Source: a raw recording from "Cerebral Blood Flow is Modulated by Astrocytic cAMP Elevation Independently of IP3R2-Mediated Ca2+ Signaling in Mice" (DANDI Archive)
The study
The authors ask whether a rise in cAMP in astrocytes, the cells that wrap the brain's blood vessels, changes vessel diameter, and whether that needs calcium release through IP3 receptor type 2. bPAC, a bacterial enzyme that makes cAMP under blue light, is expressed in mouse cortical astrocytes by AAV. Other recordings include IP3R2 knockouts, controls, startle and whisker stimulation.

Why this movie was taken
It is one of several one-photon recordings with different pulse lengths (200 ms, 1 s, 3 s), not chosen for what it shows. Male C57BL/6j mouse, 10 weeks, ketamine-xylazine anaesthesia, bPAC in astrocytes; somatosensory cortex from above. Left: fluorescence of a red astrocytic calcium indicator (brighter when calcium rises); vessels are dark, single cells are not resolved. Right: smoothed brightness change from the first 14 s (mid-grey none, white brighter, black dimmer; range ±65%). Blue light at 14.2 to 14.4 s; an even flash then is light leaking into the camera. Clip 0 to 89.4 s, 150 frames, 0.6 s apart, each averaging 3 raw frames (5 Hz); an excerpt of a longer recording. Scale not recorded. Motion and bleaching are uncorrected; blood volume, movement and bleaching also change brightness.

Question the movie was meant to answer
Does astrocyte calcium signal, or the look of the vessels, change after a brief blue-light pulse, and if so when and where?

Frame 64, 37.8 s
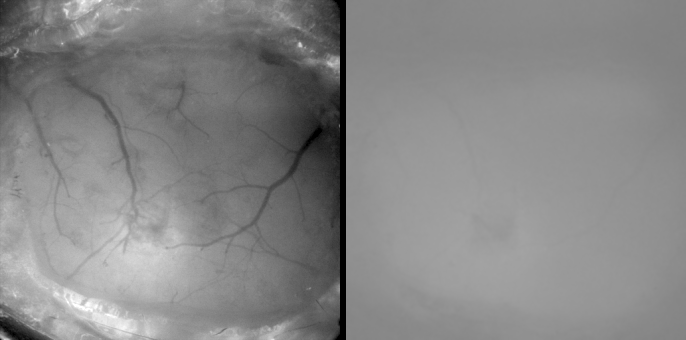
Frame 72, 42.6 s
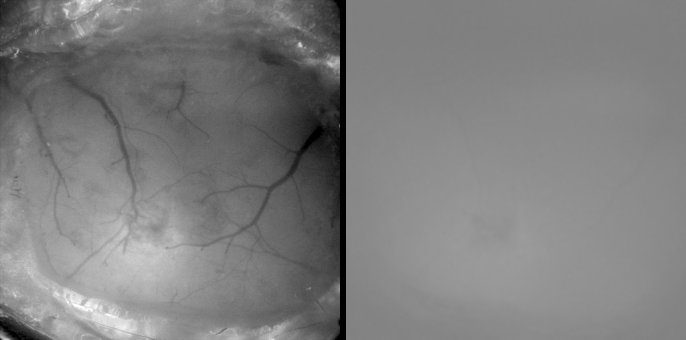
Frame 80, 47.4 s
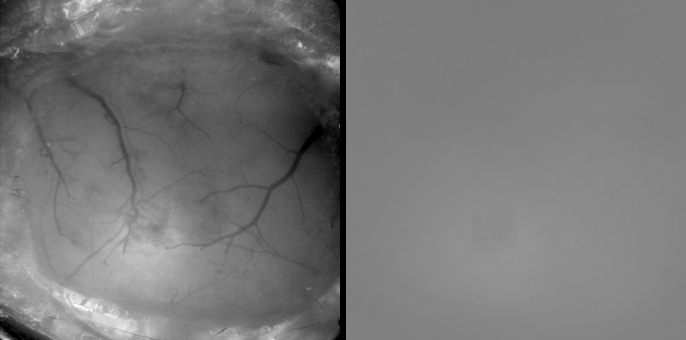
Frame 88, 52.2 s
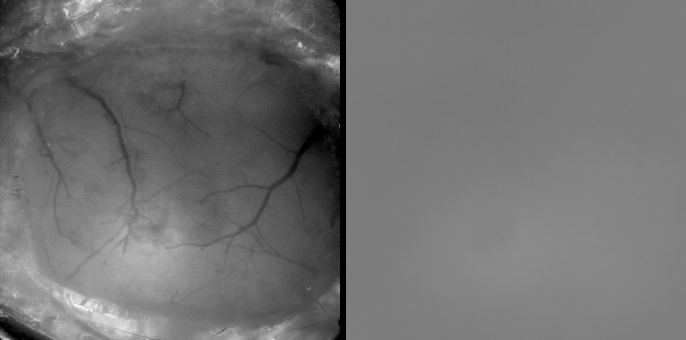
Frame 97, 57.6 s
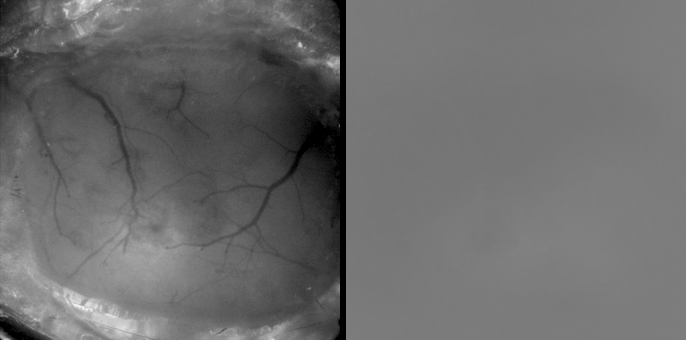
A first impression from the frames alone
The decay speeds up about 22 s after the pulse, after a slow shelf, and runs through baseline. Seen: by the notes' readings, the signal drifts down at about 0.5% per s until about 36 s, then falls at about 0.9-1% per s. It does not ease at baseline and levels off only near 69 s. Established: clearance alone should slow as calcium nears rest. Inference: a second process begins late. Candidates are the end of cAMP-supported residual release, or delayed dimming from added blood in unresolved capillaries and parenchymal arterioles. The second would be a hidden vascular response that surface calibre misses.

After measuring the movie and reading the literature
Astrocyte glow lingers, then drops faster
After a brief blue flash that raises cAMP in mouse brain astrocytes, their calcium-dependent glow lingers on a slowly falling shelf and then, clearly in one of six recordings, dims faster from about 22 s after the flash; in both animals filmed with a five-times-longer flash as well, the glow took longer to return to its starting level.

What cannot be tested comes first: no knockout or no-bPAC recording, cAMP trace or blood-volume channel was available, and the source paper was not reachable. Cause is therefore inferred.

What is seen is real. Astrocytes given 200 ms of blue light brighten by 53%, lose half of that quickly, then sit on a slow shelf and afterwards dim faster. The rate goes from 0.65 to 0.90% per second at 36.2 s (34.1-38.3), in every quadrant, and the trace passes its starting level at 53 s before flattening near -6%. Exponentials cannot speed up, and fail; a fast exponential with a late sigmoid fits to the noise. Motion, lamp and clipping do not explain it. Pooling regions that each decay exponentially would give a convex curve, and averaging three frames (0.6 s) cannot bend ten seconds of decay. The excerpt does limit us: earlier pulses and recovery after 89 s are not shown, and baseline drift is judged from only 14 s.

The sharp bend was clear in 1 of 6 movies. The other two 200 ms animals show a straight ramp and no overall acceleration. The fall below baseline appears in 6 of 6 raw traces, but removing each baseline slope leaves it clear in only two, including this movie, and abolishes it in three. It is not a general result here.

Two animals were filmed with both 200 ms and 1 s pulses. In 2 of 2 the longer pulse delays the return to baseline, by 20 and 24 s raw, or 34 and 21 s detrended. This favours one saturated cascade, in which calcium is held up until cAMP, or a step below it, drains through a threshold. It is compatible with the reader's first candidate, the end of cAMP-supported calcium. A published 10 s half-time for bPAC-evoked currents predicts 23 s, an order-of-magnitude match. Against it: the fall also broadens with dose, the peak rose in one of the two animals, three straight segments fit better than a sigmoid in 3 of 6 movies, and a 3 s pulse in another animal ended sooner than either 1 s pulse.

The reader's second candidate, hidden blood-volume dimming, remains open. Two left-hand vessels recover or widen where acceleration is strongest, perhaps only because their width follows brightness; most others change little. Chance superposition of a slow wave is also open, given the lack of repeats.

The nearest paper opened, PMC8522238, already shows that longer light prolongs cAMP signals in neurons. What remains new is a modest kinetic detail: an astrocyte calcium shelf that lengthens with pulse length, with one clear late acceleration.

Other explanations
(1) Slow spontaneous change, by chance, on a straight ramp, making the bend specific to this recording (about 20%). For: 0 of 5 repeat; ripples in C. Against: bend is about ten times or more the 0.2% baseline noise by the time it has built up. (2) Delayed blood-volume dimming as main cause of the bend (about 20%). For: far-left vessel width -5.0% (31-35 s) to +3.6% (50-54 s) and upper left trunk -2.2 to +0.9%, in the region of strongest acceleration; blue light dilates vessels in naive mice. Against: six of the other seven usable vessels change by under 2.5 points, thin ones being noisy; a 3% injected widening was recovered as 2.5-2.9% in the two vessels tested; the total fall from +15 to -6% is large for occlusion (inference). Width follows brightness at both doses, so it may be measuring leak. Capillaries cannot be tested. The right trunk's 8% widening is display clipping. (3) Indicator pH response after cAMP-driven metabolism (about 10%): untested. (4) Lamp, motion, clipping (under 5%): checks. For the -6% end level, separately: baseline drift or bleaching could produce it in 3 or 4 of 6 movies, although B's floor is flat, which a continuing drift would not give; in the main movie drift does not explain it, and true low calcium, blood and pH remain open.

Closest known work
Nearest: PMC8522238 (opened): bPAC in hippocampal neurons; cAMP-evoked currents decay with 10 s half-time, and longer pulses of the variant PACmn give larger, longer currents. Same: duration grows with pulse length. Left as new: astrocyte calcium signal in vivo, with a shelf and, once, a faster late fall. PMC10487464 (opened): optogenetic Gq in astrocytes; light dilates arterioles modestly, equally in controls; no late break in passages read. PMC5290324 (opened): light alone dilates vessels in naive mice, end-foot calcium about -4%; bears on the blood rival. PMC12119086 (opened): blood changes apparent GFP signal, about 1% at locomotion onset in two-photon, widefield similar. PMC12440239 (opened): ChR2 astrocytes, response width depends on light duration, different actuator and much longer light. PMC6981284 (opened): astrocyte calcium and cAMP after noradrenaline; no bPAC pulse decay in passages seen.

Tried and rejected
Motion, lamp, gamma or clipping, and steady bleaching in the main movie as causes. Break at one fixed time after every pulse: rejected, 0 of 5. General undershoot in all movies: withdrawn after removing baseline slope. Pure time-shift of one sigmoid with dose: poorer joint fit. Shelf end set by local peak brightness: Spearman -0.24 to 0.43 in five movies, 0.89 in the 3 s one. Most concave points elsewhere fall at 73.0, 48.4, 46.0, 65.8 and 54.4 s, with slope changes -0.006 to -0.204 %/s against -0.248 in the main movie; these are selected extremes, so they do not show a repeat, although the -0.204 in 1 s B at 65.8 s may be a later bend.

